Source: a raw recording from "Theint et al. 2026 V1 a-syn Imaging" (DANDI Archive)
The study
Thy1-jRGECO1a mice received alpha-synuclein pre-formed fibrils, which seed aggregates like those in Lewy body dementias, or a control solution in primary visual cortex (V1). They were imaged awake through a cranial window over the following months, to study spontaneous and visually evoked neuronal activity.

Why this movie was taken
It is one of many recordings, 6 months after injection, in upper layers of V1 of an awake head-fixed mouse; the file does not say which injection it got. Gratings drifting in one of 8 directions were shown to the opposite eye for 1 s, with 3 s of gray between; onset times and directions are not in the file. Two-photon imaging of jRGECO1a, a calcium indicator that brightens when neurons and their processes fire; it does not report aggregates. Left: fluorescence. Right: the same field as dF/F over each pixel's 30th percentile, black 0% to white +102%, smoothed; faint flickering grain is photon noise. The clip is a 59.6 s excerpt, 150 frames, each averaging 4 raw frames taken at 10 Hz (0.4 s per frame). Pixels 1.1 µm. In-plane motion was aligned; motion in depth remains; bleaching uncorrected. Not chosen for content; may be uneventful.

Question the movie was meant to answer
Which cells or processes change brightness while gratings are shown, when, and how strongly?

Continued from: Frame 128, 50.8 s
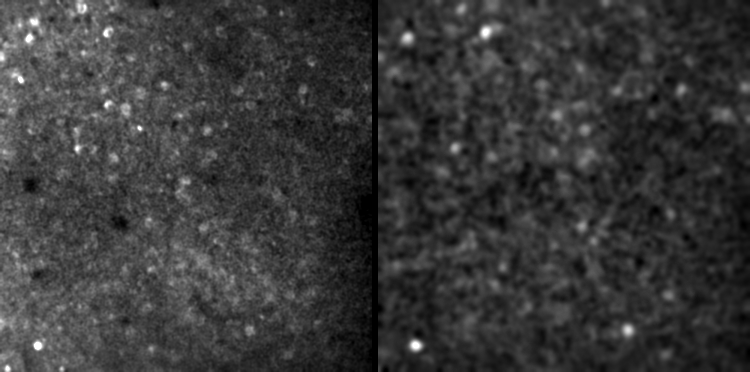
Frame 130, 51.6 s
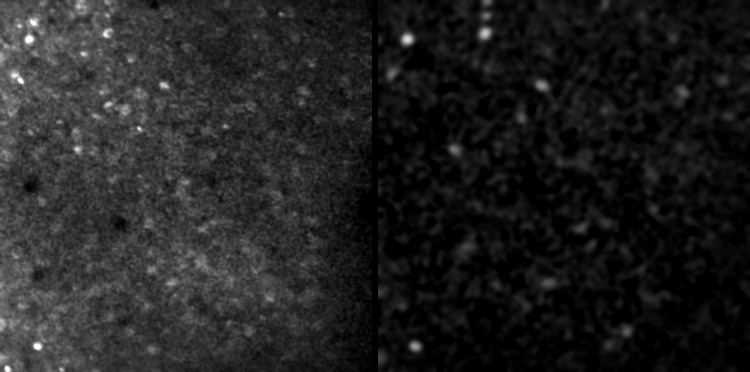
The network drains back toward silence, leaving a handful of neurons that behave individually. The soma near the top brightens further at 51.2 s and is weaker but clear at 51.6 s, which supports a real burst. The short column of spots above it at 51.6 s has no clear counterpart in the fluorescence and may be an edge artefact rather than a dendrite.

A second soma, already a dim ring at 50.8 s, jumps to near the top of the scale at 51.2 s and partly fades, probably a brief burst. A cell near the upper corner strengthens at 51.2 s and holds most of its signal as its surroundings dim, favouring continued spiking. The compact source near the lower corner declines stepwise at a fixed site, as clearing calcium would.

The neuropil falls at 51.2 s and is near or below baseline by 51.6 s, when many rings are also less distinct. Shared input may have ended, but a depth shift probably contributes. The group lasted about a second, close to the duration of a grating, and its cells had risen together at 50.8 s on the same 4 s beat as before, so a visual response remains the simplest reading.

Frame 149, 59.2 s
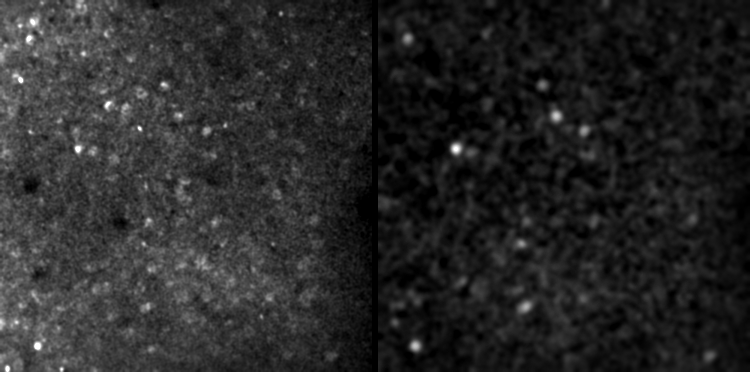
The network runs through two more cycles of group firing separated by near silence. At 52.8 s four somata stand out over low neuropil. One low in the field exceeds the dF/F scale at 53.2 s. Another, above mid-field, stays strong from 53.2 s, exceeds the scale at 54.0 s and is weak by 55.2 s, probably sustained spiking followed by calcium clearance. At 54.8–55.2 s about ten sources join over raised neuropil, including the lower-corner source and, strongest at 55.2 s, a compact source left of mid-field; few remain at 56.8 s and almost none at 58.0 s.

The neuropil climbs again from 58.4 s and peaks at 58.8 s, 4.0 s after its 54.8 s peak, as two cells low in the field fire strongly at 58.4 s. By 59.2 s the compact source is strong again, and the 54.0 s soma is modestly active beside a brighter neighbour. Four sites active at 51.6 s are bright again, including the lower-corner source, which has now fired on three successive 4 s beats. That timing fits gratings.

A small constant spot is raised from 52.8 to 58.0 s and dim at both ends, so the tissue probably drifted slowly in depth. Such drift can alter amplitudes, but it is too slow to make the 4 s rhythm.

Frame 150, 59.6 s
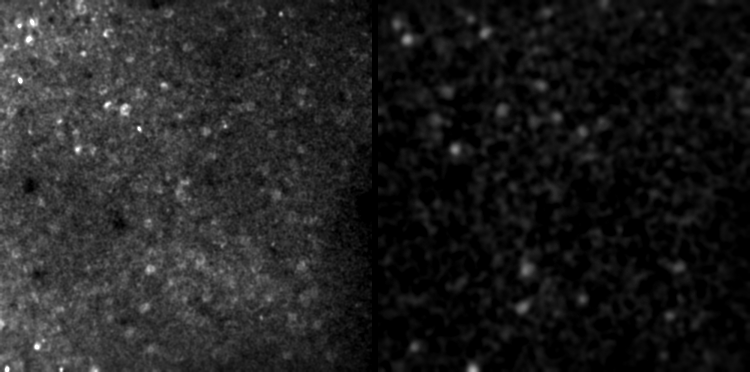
The network hands over once more to a partly different set of cells as the neuropil drains toward baseline. The compact source left of mid-field and the lower-corner source both dim at fixed sites, as clearing calcium would produce. The 54.0 s soma and its brighter neighbour also fade. A soma low in the field and a source at the lower edge brighten again to a moderate level, having both fired strongly at 58.4 s, as does a ring-shaped soma above mid-field. Rises against falling neuropil favour spiking.

Over the minute, activity was sparse within any one frame, yet it was not random in time. The neuropil and about a fifth of the active sites kept to a 4 s rhythm, the grating spacing, and the same small subsets returned after 8, 12 or 20 s. Black-screen activity in the same mouse a month earlier showed no such rhythm, so much of this firing was probably visually driven, with spontaneous bursts on top. Which direction drove which subset cannot be read without the stimulus record, and nothing here indicates which injection the mouse received.

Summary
Upper-layer V1 neurons fire sparsely and by turns, but on a shared 4 s beat. Spikes admit calcium, jRGECO1a brightens, and the signal fades quickly as calcium clears. About seven cells were strong together at 1.6 s, and the largest early group, led by one bursting soma, fired at 4.4 s. A quiet stretch with small events followed until 12.4 s. Strong events came at 14.4, 18.8–19.2, 22.4, 25.6–26.4, 30.0–31.2, 32.4–33.6, 49.6–51.2, 53.2–55.2 and 58.4–59.2 s, separated by lulls near 16.0, 24.4, 44.0 and 58.0 s. Some cells, such as the soma beside a dark gap at 25.6–26.4, 30.0–30.4 and 32.4–33.6 s, stayed bright for about a second, probably through continued spiking.

The neuropil rose and fell with the groups. Its falls within 0.4 s are compatible with the 0.11–0.18 s half-decay reported for Thy1-jRGECO1a mice (PMC6181368), and most came without unusual change in the structure in focus. Depth shifts probably contributed at 18.8, 42.8 and 50.8–51.6 s, with slow drift late in the clip.

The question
The movie answers this in part. Scattered somata and compact sources brighten, many moderately and some beyond +102%, usually for a second or less. Mean fluorescence, mostly neuropil, has its strongest rhythm at 4.0 s, with an average swing of about 7%. The swing scales with local brightness, so stray screen light is not its main source. Of the 60 most similar pairs of activity patterns more than 2 s apart, 51 are separated by a multiple of 4 s to within 0.4 s, where about 18 would be expected. About a fifth of active sites keep this rhythm, most of them peaking 1.6–3.2 s into each 4 s cycle counted from the clip's start. Another grating recording of this mouse shows the same recurrence, and a black-screen recording does not. Gratings are therefore the most likely drive, although exact onsets and directions cannot be recovered, and movement evoked by the gratings may add to the signal. Treatment effects cannot be judged.

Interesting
1. Small subsets returned at whole multiples of 4 s. A pair near the two lower corners fired at 2.8, 14.8, 34.8 and 46.8 s, and a group including a soma near the top fired at 18.8, 30.8, 38.8 and 50.8 s. These may be cells sharing a preferred direction, activated whenever it was repeated. Confidence in stimulus locking is high, in shared tuning moderate. The stimulus log would test it directly.

2. The source near the lower corner fired at the same point in most cycles, including every one from 14.8 s on, though weakly at 27.2 s. It may be a cell with broad direction tuning, or a process cut in cross-section. By contrast, the cycle at 5.2–7.2 s drew almost no response anywhere, perhaps because of the animal's state or a closed eye. Pupil and running records would separate these.

3. A process leaving the burst soma brightened at 4.4 s and almost vanished by 4.8 s, before the soma had recovered. Back-propagating spikes may have loaded a dendrite that cleared calcium sooner. Confidence is low to moderate, because weak signal or a depth shift could do the same. Faster imaging of several planes, with the dendrite traced, would test it.

